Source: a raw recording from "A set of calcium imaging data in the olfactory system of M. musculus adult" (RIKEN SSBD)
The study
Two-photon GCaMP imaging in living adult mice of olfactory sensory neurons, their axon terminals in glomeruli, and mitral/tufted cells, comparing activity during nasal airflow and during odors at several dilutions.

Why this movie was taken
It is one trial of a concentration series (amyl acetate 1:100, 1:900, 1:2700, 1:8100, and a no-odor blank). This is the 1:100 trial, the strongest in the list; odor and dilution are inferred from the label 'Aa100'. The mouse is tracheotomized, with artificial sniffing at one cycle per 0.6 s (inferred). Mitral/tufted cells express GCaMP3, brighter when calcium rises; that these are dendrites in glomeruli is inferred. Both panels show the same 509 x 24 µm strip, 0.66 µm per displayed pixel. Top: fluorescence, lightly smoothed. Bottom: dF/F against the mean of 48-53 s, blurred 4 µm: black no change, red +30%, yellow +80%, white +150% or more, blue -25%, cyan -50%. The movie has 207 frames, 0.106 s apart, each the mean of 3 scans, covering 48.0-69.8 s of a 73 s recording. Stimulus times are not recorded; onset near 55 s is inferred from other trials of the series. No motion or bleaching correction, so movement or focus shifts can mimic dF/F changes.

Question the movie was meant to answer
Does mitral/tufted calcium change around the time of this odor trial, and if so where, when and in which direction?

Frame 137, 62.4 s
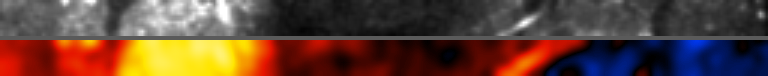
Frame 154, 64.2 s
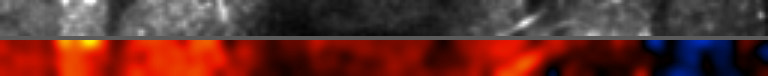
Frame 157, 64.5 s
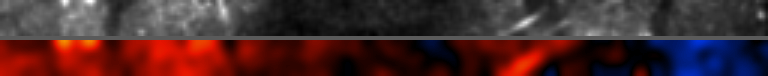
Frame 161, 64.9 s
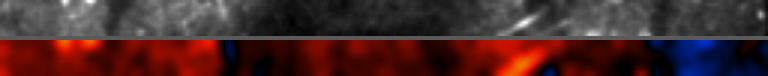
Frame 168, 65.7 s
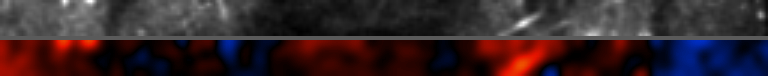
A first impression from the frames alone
After about six seconds of pulsed response, one glomerulus makes a smooth, pulse-free calcium surge, the largest in the strip. Seen: with crests of about +43–50% and troughs near +24% until 61.5 s, the patch climbs smoothly to about +85–90% at 62.2–62.7 s and decays over about 1.5 s. The whole patch fills evenly and its mesh stays sharp, so refocusing is a poor explanation. The dim middle region keeps cycling at 62.3, 62.9 and 63.6 s, so the sniff continues while this patch stops following it. Inference: falling odor may release tufts held back by inhibition or by saturated sensory neurons. Alternatively, the tufts may enter a self-sustaining glomerular depolarization. Established: mitral cells can produce long-lasting, glomerulus-wide depolarizations in slices, and these would outlast single sniffs. The pulses could also be hidden if calcium approaches a level where GCaMP3 responds weakly. The surge is called an odor-off response only because the likely odor end is near 62 s, and that time is not recorded.

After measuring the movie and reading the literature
Strongest odor leaves a late glomerular calcium surge
In the single trial at the strongest odor dose, one glomerulus in a mouse's olfactory bulb first dims, then responds weakly in step with each sniff, and reaches its highest calcium only about when the odor probably ends, in a swell that hardly follows the sniffs.

What cannot be tested comes first. There is one trial at 1:100, no valve record, no varied odor duration and no sensory-axon recording. The surge is seen; its link to odor offset and its mechanism are inferred.

Mitral and tufted cells send tufts into glomeruli, where sensory neurons drive them. One glomerulus, about 100 µm wide, was followed through an amyl acetate dilution series with regular artificial sniffs. At 1:100 it pulses with each sniff, crests 83-88 and troughs near 40, until 61.2 s. The next trough stops at 73, calcium climbs to 149-158 at 62.2-62.7 s, and it falls over about 2 s. The sniff-locked part drops from 22 to 3-6, while injected pulses are recovered at 16-28 and the dim region keeps cycling. All 40 tiles of the patch show it; the raw gray level is also the highest of the series. Focus, clipping, baseline choice and frame averaging do not explain it.

The other dilutions change the reading. In 3 of 3 weaker trials the glomerulus rises quickly to higher pulsing plateaus. At 1:100 it first dips, then ramps to a weaker one. Aligned to first response, the last full crest of the weaker trials is at +6.46 s, and the 1:100 trace breaks away at +6.0 to +6.5 s. The late rise is large at 1:100, small at 1:900 and absent in the other two odor trials and the blank. Pulse loss on the fall occurs in 4 of 4 odor trials, so it is not the special feature.

The best reading is a falling-odor response of a glomerulus held down by strong odor, through inhibition or sensory-neuron saturation. Two other areas stay raised late only at 1:100, as lingering odor would give. A self-sustaining depolarization is possible but not needed. Indicator saturation cannot account for the smooth fall.

Against this: a fixed latency from onset fits as well. Half-fall times are not strictly graded, and the two weakest doses do not differ. Dose is confounded with trial order, and resting brightness drifts across trials. The blank responds in two areas, so valve switching has effects of its own, and one neighbor rises briefly near 61.5 s.

The nearest paper opened reports duration-tracking OFF responses to isoamyl acetate in juxtaglomerular neurons. Mitral off-responses and weaker glomerular responses at high dose are also known. What may be left is their combination in one glomerulus across dose. The source paper was not accessible, and its Figure 6/S6 probably plots this series.

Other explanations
1. Saturated or blocked sensory neurons relieved as lingering odor clears (about 33%, sub-case of the main reading). For: weak plateau at the top dose, persistent L0/L1. Against: does not alone explain a peak above all weaker-dose crests.
2. Release of tufts from inhibition (about 32%, sub-case). For: initial dip; R1 and R2, suppressed in odor, recover at about the same time. Not separable from 1.
3. Self-sustaining glomerular depolarization (about 10%). For: rise within one frame across the patch, long fall. Against: pulse loss on the fall also occurs in 3 of 3 weaker trials, two of which have no surge.
4. Late change in delivered odor or airflow (about 12%). For: no concentration record; blank shows L1 and dim responses from 55.1 s that end near 62 s, so valve switching itself does something. L1 at 1:100 also rises from 44 to 70 at 61.3-61.7 s. Against: L0 falls (68 to 48) while the patch surges, and averaged L1 is flat (52, 53).
5. Fixed-latency late phase of the ramp (about 8%). Crests had flattened (88, 86) before the abrupt break, but duration never varies.
6. GCaMP3 saturation as the whole account (about 3%). Possible at 149-158, but pulses stay at 1-6 during the fall through 130-65, levels where weaker trials pulse at about 18-20.
7. Focus, motion, display or averaging (about 2%).
Possible contributor: airflow and odor pulses of opposite phase partly cancelling. Phase shifts about 180 degrees between air and odor in 1:100, 1:2700 and 1:8100 and about 150 degrees in 1:900.

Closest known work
Nearest: PMC3578271 (passages read). Mouse juxtaglomerular neurons have OFF responses to isoamyl acetate whose latency follows odor duration. Same: late rise in the glomerular layer, related ester. Differs: juxtaglomerular cell bodies, not M/T tufts; offset proven there by varying duration, not here.
PMC4219419 (passages read): mitral cells occasionally show off-responses; none in almost 1000 external tufted pairs. Differs: cells, no dose series of one glomerulus's offset in the passages read.
PMC11908152 (passages read): nearly half of M/T glomeruli in awake mice respond less at high concentration, explained by inhibition. Same: weaker response at the top dose. Differs: word search for offset, rebound or odor removal found nothing.
PMC8059884 (passages read): glutamate onto M/T dendrites can rise slowly or outlast odor. Differs: no dose-dependent late surge in the passages read.
PMC6397952 (passages read): M/T cells responding to concentration decrements. Differs: spikes, concentration steps.
PMC8127944 (passages read): cites rebound excitation of tufted cells after inhibition.
PMC3610170 (passages read): apparent offset responses can come from sniff bursts; here the dim region cycles regularly.
PMC8578712 (passages read): cites prolonged M/T responses involving metabotropic receptors.
PMC3761593 and PMC3098702: tried, not available.
Left as possibly new: the change within one glomerulus, with dose, from plateau to dip, weak ramp and late surge with loss of sniff locking.

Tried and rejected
Focus and motion (pattern correlation, shift, spatial profile), clipping, repeated frames and baseline choice (raw gray level) were checked and do not produce the surge. Missed pulses: sinusoid injection recovers them. Sniff machine stopping: the dim region keeps cycling. 'Pulse-free' as a mark of the surge: rejected, 4 of 4 odor trials lose pulses on the fall. A strict four-step dose gradient: dropped, because the two weakest doses do not differ. R2 recovery as an odor-end marker: dropped, as it gave 60.6 s even in the blank.
Processing: the mean of 3 scans per 0.106 s frame is short against the 0.6 s cycle, and pulses are visible before the surge and in the dim region during it, so averaging did not erase them. The 48.0-69.8 s excerpt contains baseline and return. Field shift between trials is up to 5 px, small against the patch.

